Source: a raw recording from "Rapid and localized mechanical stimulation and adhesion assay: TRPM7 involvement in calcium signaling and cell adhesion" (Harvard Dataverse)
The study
The authors vibrate the gel beside human umbilical vein endothelial cells (HUVECs) with a glass probe and measure intracellular calcium. One series varies the gel coating to alter adhesion; another compares TRPM7 siRNA with non-targeting siRNA.

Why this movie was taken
It is one of many recordings in the coating series, collected to compare calcium signals between coatings. The file label FN is read as the paper's Low Fn condition: 20 kPa polyacrylamide with 5% of the normal fibronectin, no crosslinker, no siRNA; 37 °C. Left: DIC. Right: same field, YPet/ECFP ratio of the Cameleon calcium sensor (higher = more calcium), log colour scale: blue ≤1.5, cyan 2.0, green 2.7, yellow 3.7, red ≥5. Brightness follows sensor fluorescence; colour in dim areas is unreliable. 40x widefield; pixel size not recorded. 19 unevenly spaced frames over 373 s: frames 1-5 every 30 s (0-120 s), a pause, then frames 6-19 from 245 s, 6-12 s apart. The stimulus falls in the pause: a probe set about 6 µm from the cell edge is briefly vibrated (about 207 Hz) and lifted. The vibration is not filmed, and its exact time and position are not logged. Fluorescence was smoothed and background-subtracted, without bleach or drift correction.

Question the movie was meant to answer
Does the calcium ratio or the cell's appearance differ before and after the vibration on this coating, and if so where and when?

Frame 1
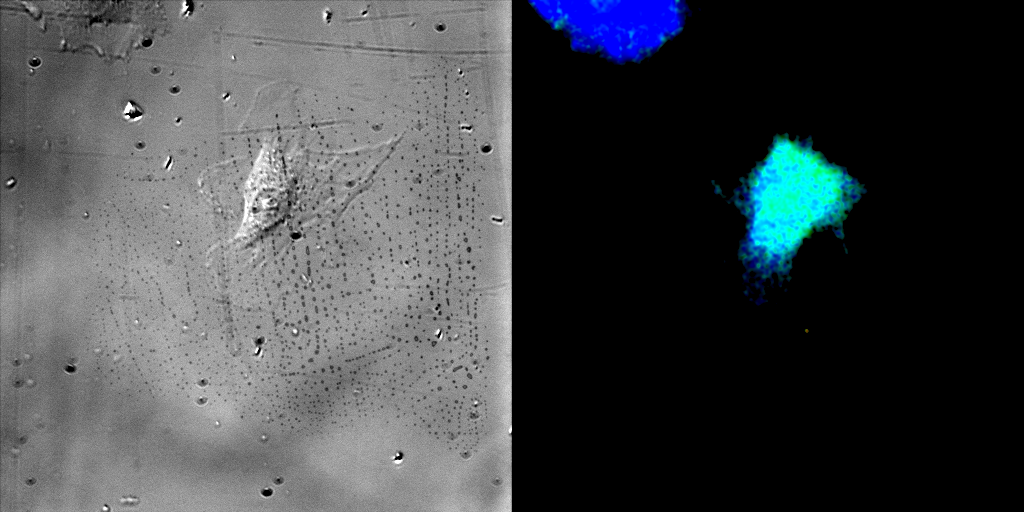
The system is a single endothelial cell attached through integrins to a soft gel carrying little fibronectin, so it probably has fewer anchorage points than on the full coating. Endothelial cells generally keep cytosolic calcium near 100 nM by pumping it out of the cell and into the ER. Stretching the membrane or adhesions can open channels, TRPM7 being the study's candidate, and ER release can amplify the entry. Cameleon reports this because calcium-bound calmodulin folds onto its partner peptide, bringing ECFP and YPet closer and raising the ratio. The vibrating gel will test whether force passed through these sparse adhesions raises calcium.

For now the cell is unstimulated and appears to be at rest. DIC shows a thick, granular central body, thin lamellae and tapering processes, so it has spread and polarised despite the sparse ligand. Its ratio sits near 2.0 through the body, with no local hotspot; the slightly higher values along one flank could be a mild calcium gradient, but imperfect channel alignment is as likely. Dim thin processes cannot be read reliably. A neighbour at the field's edge reads 1.5 or below, perhaps from lower resting calcium or from different sensor expression or autofluorescence. One frame cannot establish a stable baseline.

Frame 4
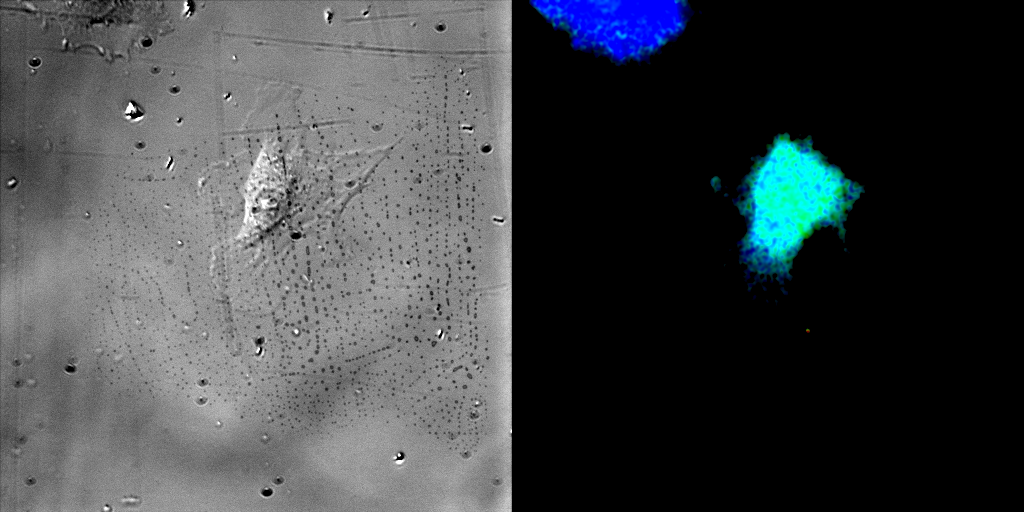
The cell is holding its resting calcium steady while its margin keeps remodelling. Cameleon still reads about 2.0 through the body, and the small patches of higher ratio flicker from frame to frame without growing or spreading. Pumps are therefore probably balancing the resting leak, with no spontaneous calcium wave at the sampled times. At the recording's 30 s spacing this fourth frame falls at about 90 s, still before the vibration, so it strengthens the baseline.

The long tapering process is already being drawn in: the fork where its two edges meet has moved a few micrometres toward the body, a little in each frame, so traction there probably slightly exceeds what the adhesions hold. On the opposite side a thin extension gathers into a small rounded knob, seen in both DIC and sensor fluorescence. This is probably a ruffle or a retracting tip whose few adhesions have let go, though a bleb is possible; its ratio is too dim to link it to calcium. The neighbour's margin also reshapes, while its ratio remains at or below 1.5. Hubs of unprovoked protrusion and retraction over minutes are normal in sparsely plated endothelial cells of this type [PMC11378911], so later shape changes cannot automatically be credited to the vibration.

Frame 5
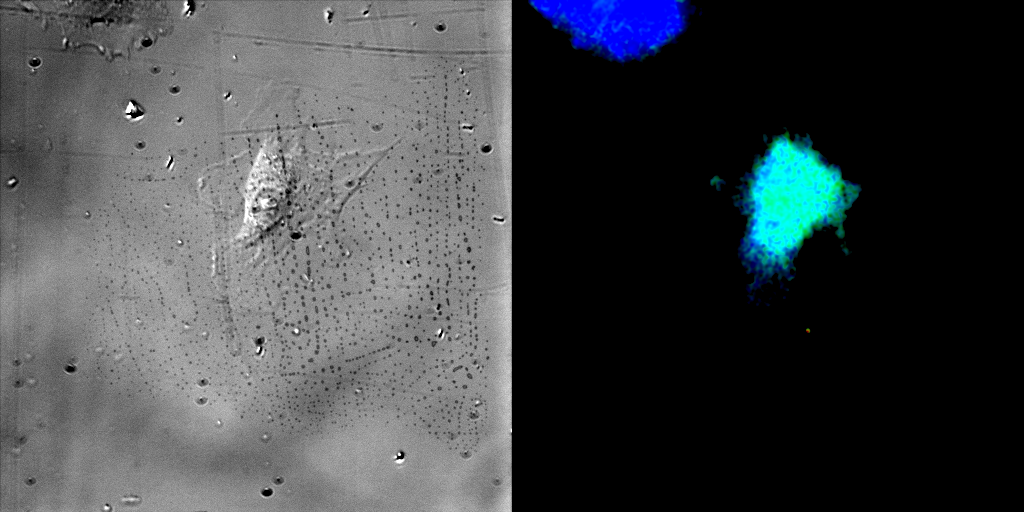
The cell is still holding its resting calcium set point: Cameleon reads about 2.0 across the body, and the patches of higher ratio change place without spreading, so they look like noise rather than local release. The slightly raised rim along one flank also stays put while the opposite rim reads slightly low, which fits channel misalignment better than a developing signal. The neighbour remains at or below 1.5.

The long process keeps drawing in. Its fork now lies about 4 µm nearer the body than at the start, roughly 2 µm per minute, and the sensor-filled corner at its base has begun to pull inward too. Contraction is therefore probably winning slowly over the adhesions on that side before any vibration. The knob persists in DIC; its ragged outline in the sensor signal lies near the detection limit and does not show that it is breaking up. The rim of the lower lamella looks fainter in DIC, perhaps because it is flattening.

By the recording's schedule this is the fifth frame, about 120 s, and the last before the pause. Five samples now support a stable calcium baseline, although brief spikes between 30 s samples could be missed. The shape, by contrast, is not at a steady state when the pause begins.

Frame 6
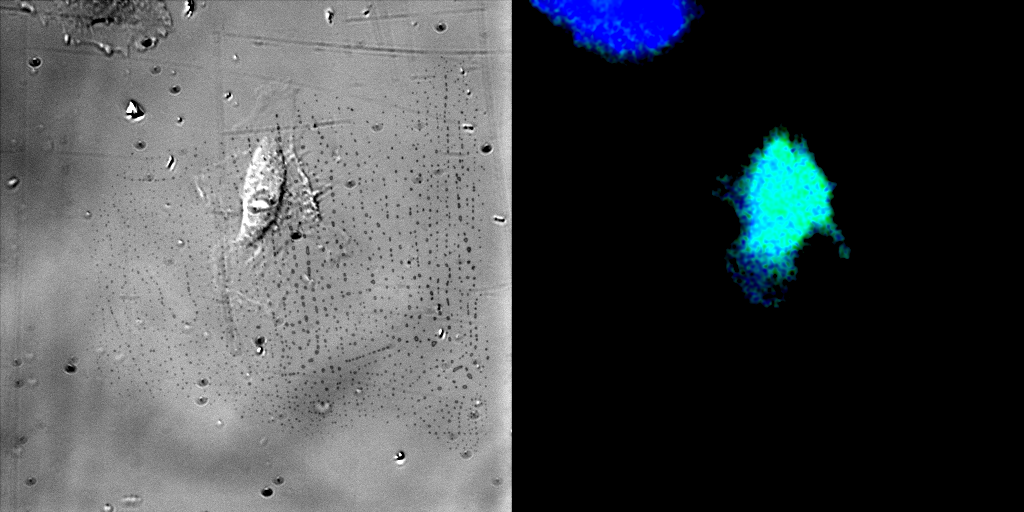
The cell has abruptly drawn in its long tapering process and much of the lamella on that side, while its resting calcium set point looks unchanged. This sixth frame falls at about 245 s on the recording's schedule, so it is the first after the vibration. In DIC the process is gone and a ragged, spiky ridge stands beside a narrower, more refractile body, roughly 40 µm from where the tip had been; the sensor-filled corner has pulled in by about 10 µm. Averaged over the pause this is about ten times faster than the earlier creep. Actomyosin contraction against a few weak adhesions probably caused it; the vibration could have broken them, but a process already creeping inward could also have snapped free by itself.

At the lower end the lamella has buckled rather than spread. Its outer edge was already visible in DIC before the pause, and bright folds now lie at or just inside that line. Its sensor signal has about doubled, so the sheet has probably slackened and thickened as tension was released and cytoplasm was pushed into it. The neighbour's margin also reshapes.

Cameleon remains near 2.0, within the earlier flicker, in the body, the lower sheet and the remaining thin process, and the neighbour stays at or below 1.5. In this assay imaging generally resumes immediately after stimulation [PMC3203865], so an early response should still be visible, although one that ended before this sample would be missed.

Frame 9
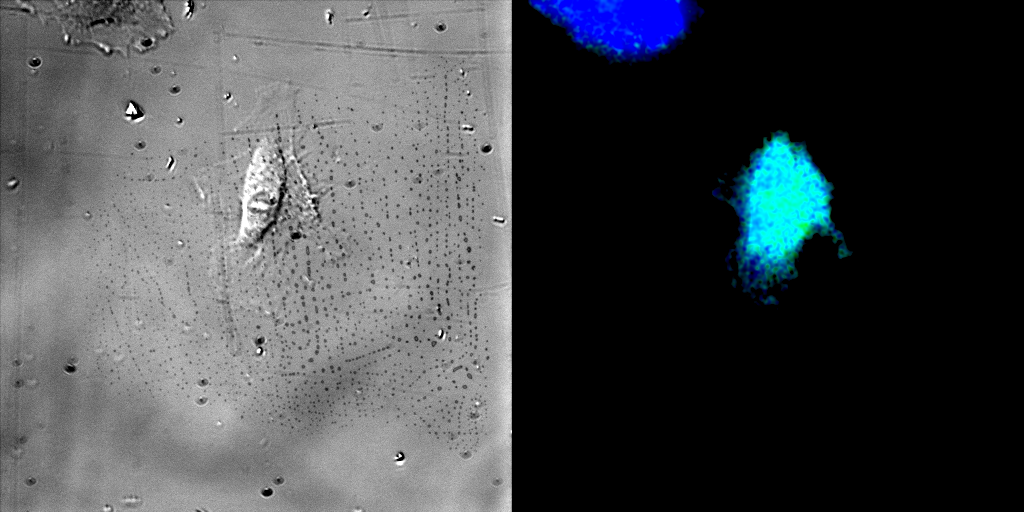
The cell is keeping cytosolic calcium close to its resting set point after the vibration, with no wave or local spike in these samples. Cameleon still reads about 2.0 across the body, perhaps slightly lower in this frame, around 270-280 s on the recording's schedule. That dip could be the tail of a small response being pumped away, but it is no larger than the flicker. A higher patch in the notch beside the thin process stays where it already was before the pause and does not spread, so it looks more like misalignment than channel entry.

Retraction has nearly stopped: the body and drawn-in flank hold their outline, and the ridge's side spikes look a little shorter, probably as residual fibres are resorbed. The buckled lower sheet is relaxing. Its bright folds fade over about 25 s and its sensor signal falls, while a small bright knot gathers at its outer margin, near the line the edge held before the pause. The body's signal hardly changes over the same frames, so the sheet is probably thinning and flattening again after its tension was disturbed. The neighbour stays at or below 1.5.

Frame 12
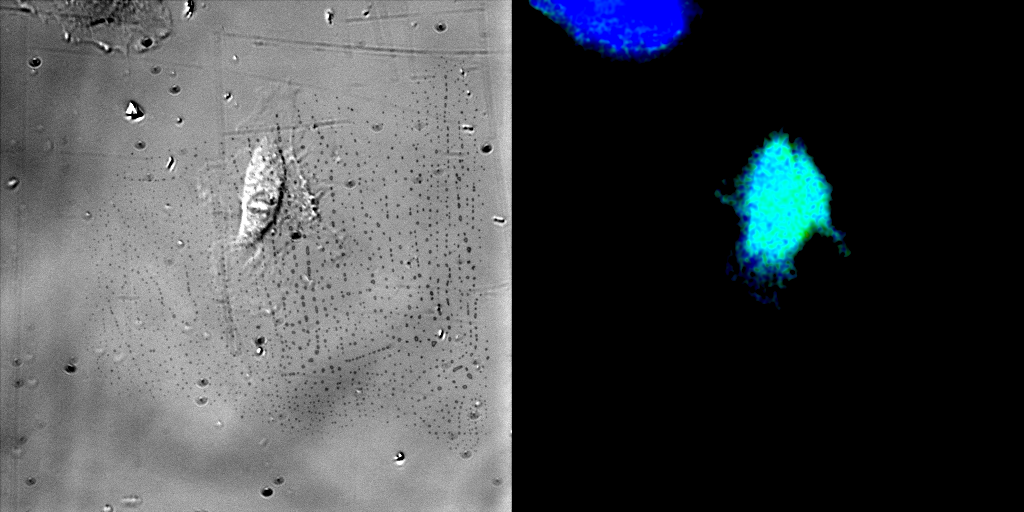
The cell is still holding calcium at its resting set point, now roughly half a minute further past the vibration on the recording's schedule (about 300 s). Cameleon stays near 2.0 across the body, and the small dip suggested in the last note does not continue. That argues against the tail of a decaying response and fits flicker better. The higher values in the notch beside the thin process stay confined to that spot, so they still look more like misalignment than channel entry. The neighbour remains at or below 1.5.

The margin keeps remodelling slowly without a calcium change. The small raised extension opposite the retracted flank loses its sharp relief in DIC, although a dim sensor-filled tip persists, so it is probably flattening or being partly resorbed. The upper part of the ridge on the retracted side also flattens while its lower part stays sharp and beaded, perhaps as loose membrane is taken up unevenly. The body stays crisp, so a focus shift does not explain this. The lower sheet keeps losing sensor signal as it thins, and its margin settles back near its former line with the bright knot still on it, probably around a surviving attachment. The retracted flank has not re-extended.

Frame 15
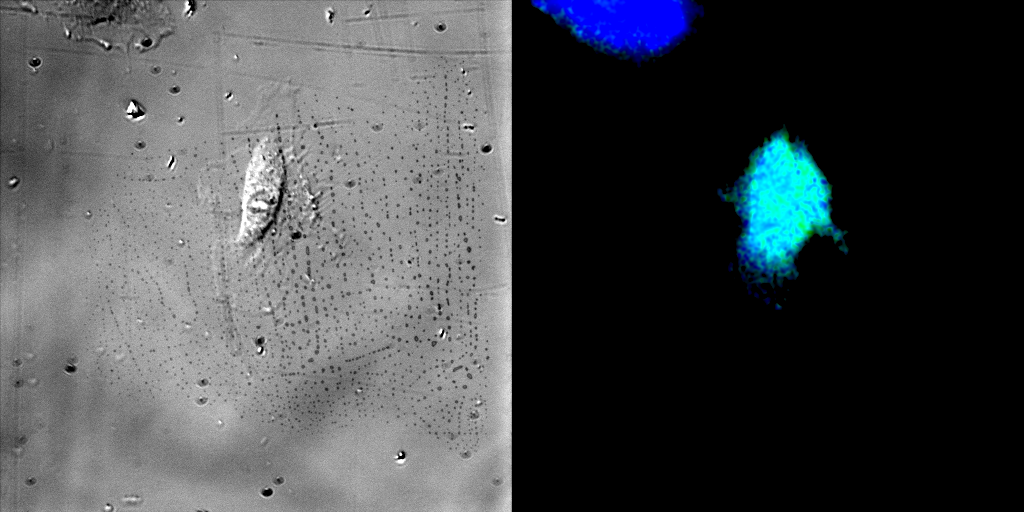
The cell is holding its resting calcium set point while its shape settles, at roughly 330 s on the recording's schedule. Cameleon stays near 2.0 across the body. Differences between successive frames go up and down, but beneath them the ratio has slipped by about 2% since the first post-pause samples and now sits slightly below its starting value. The neighbour's reading, although close to the bottom of its scale, slips the same way, so sensor bleaching is more likely than pumps clearing a response. Higher values in the notch beside the thin process still do not spread inward.

The body, drawn-in flank and thin process keep their positions, so contraction and the remaining adhesions are probably close to balance. The folds at the body's lower end become slightly less sharp in DIC, the upper part of the ridge keeps flattening, and the lower sheet's signal has fallen by about a third since the pause, all of which fits slack membrane being smoothed out. The knot on the sheet's margin persists. Without re-extension of the drawn-in flank, the earlier retraction now looks like a lasting change, though its link to the vibration remains unproven.

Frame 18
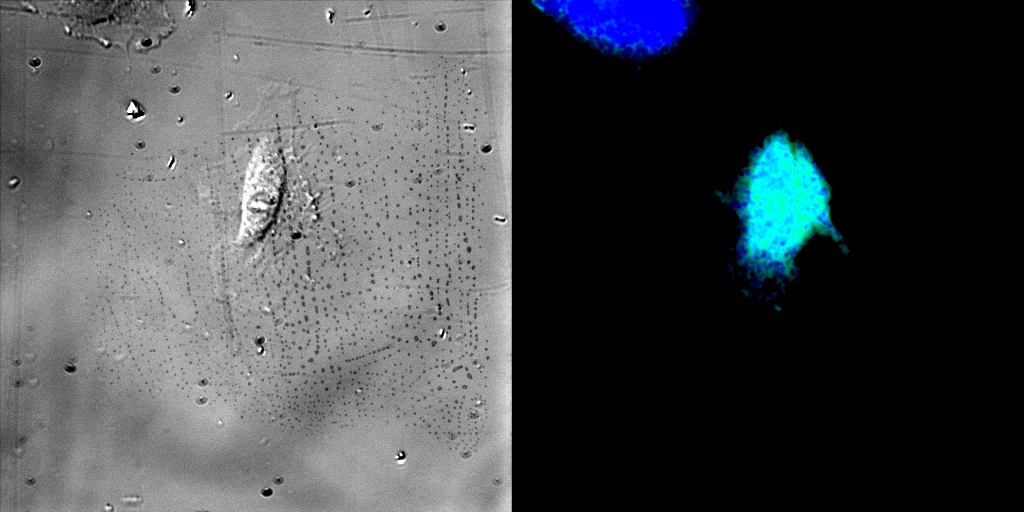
The cell is still holding cytosolic calcium near its resting set point, at roughly 360 s on the recording's schedule. Cameleon reads about 2.0 through the body. Slightly higher speckles appear in the last two samples, but they stay scattered, without a focus or a moving front, and are no larger than earlier flicker. Higher values in the notch beside the thin process strengthen and fade without spreading inward, which still argues against sustained channel entry there. The neighbour stays at or below 1.5 as its margin continues to recede slowly.

The thin process keeps nearly the same tip, but its far end has become narrower and dimmer since just after the pause, probably because cytoplasm is draining back toward the body along a strand held by a surviving adhesion. The lower sheet's signal has stopped falling, so its thinning seems complete. The body and drawn-in flank hold their shape. Contraction and adhesion therefore still seem balanced, with no sign in these frames that calcium has left its set point.

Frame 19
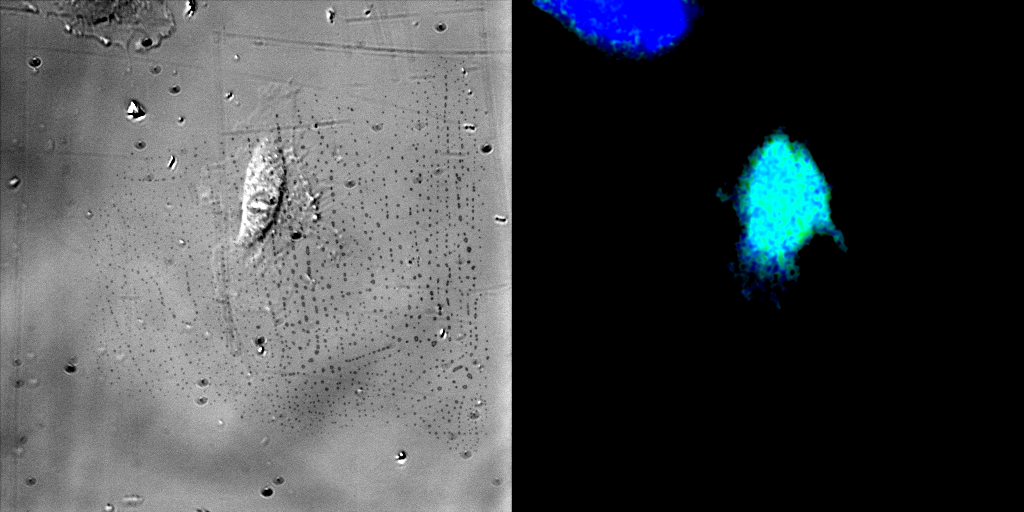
The cell ends the recording at its resting calcium set point, with its shape nearly unchanged over this interval. Cameleon remains near 2.0 through the body. Slightly higher spots beside the notch and near the thin lower sheet are small, marginal and no larger than earlier flicker, and the neighbour stays at or below 1.5.

The body and drawn-in flank hold still in DIC, the thin process keeps its tip, and the lower sheet's sensor signal is patchy without advancing, so contraction and the surviving adhesions still look balanced.

Across the movie, this cell shows no calcium rise at any sampled time after the vibration. Its lasting difference is the retracted process and lamella on one side, already present at the first post-pause sample and preceded by a slow inward creep. Sparse fibronectin may have limited force transfer to calcium channels, but it cannot be the whole explanation, because other cells on this coating did show a rise in the first samples after their pause. Weak coupling at the place where the probe stood, or loss of adhesion before force could build, are possible reasons. A transient that finished before imaging resumed, and spontaneous retraction, cannot be excluded.

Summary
This endothelial cell balances two systems. Integrin adhesions to the sparse fibronectin probably resist actomyosin contraction, while pumps and ER uptake generally keep cytosolic calcium low until channels open. Times here follow the recording's schedule.

From 0 to 120 s the cell held a resting Cameleon ratio near 2.0 and gathered a thin extension into a knob. Its long tapering process was already creeping inward at roughly 2 µm per minute, so retraction began before the vibration.

By 245 s, the first sample after the pause, the process and much of its lamella were gone, leaving a spiky ridge beside a narrower, more refractile body. The withdrawal, roughly 40 µm, averaged about ten times the earlier rate. The lower lamella buckled and thickened, its sensor signal about doubling. Over the next 90 s it lost about a third of that signal and its folds smoothed, leaving a small knot on its margin. The upper ridge and the knob flattened while the body barely changed. The ratio showed no spike or wave; it ended about 1% below its starting level, which uncorrected bleaching could explain. The neighbour stayed at or below 1.5.

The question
The movie answers partly. Calcium does not visibly rise: Cameleon averages about 2.02 in frames 1-5 (0-120 s), 2.04 in frames 6-8 (245-261 s) and 1.99 by the end, all within or close to the baseline flicker, with no spreading hotspot. In comparison recordings the same measurement does find responses: one cell on this coating rose from 2.05 to 3.03 and another from 2.09 to 2.40, both still raised at the first post-pause samples and taking about 20-40 s to settle; a third rose only weakly and locally. A transient that finished before 245 s cannot be excluded, but would have to be briefer than those.

Appearance clearly differs. Between frames 5 and 6 the cell lost its tapering process and adjoining lamella, and the loss lasted to the end; the lower sheet's buckling was temporary. Vibration could have broken weak adhesions, but the earlier creep makes spontaneous release plausible. Without a logged probe position, nearness to the stimulus cannot be judged. One cell also cannot show an effect of coating.

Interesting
1. The process was withdrawing before the vibration, then collapsed during the pause. I am fairly confident of the early creep, which progressed from frame to frame, but not of what triggered the collapse, since endothelial cells of this type also retract unprovoked over minutes [PMC11378911]. Continuous imaging of labelled paxillin and actin, with unvibrated controls, would show when adhesions release.

2. The cell retracted one side without a calcium rise at any sampled time. Rho-kinase-driven myosin can pull in the edge of such cells [PMC11378911], so contraction may have run at resting calcium, or simply followed adhesion loss. In earlier work on fully adherent cells, calcium responses to this vibration needed extracellular calcium and actomyosin contractility [PMC3203865]; adhesions that let go may therefore have passed too little force to channels. I am confident of the retraction but unsure of the mechanism. Sub-second imaging through the stimulus, with Rho kinase inhibition or BAPTA, could separate these.

3. The neighbour's ratio stayed far lower throughout. It could have lower resting calcium, but different sensor maturation or autofluorescence seems at least as likely. Calibrating each cell with ionomycin plus high calcium, then EGTA, and imaging cells without sensor, would distinguish them.

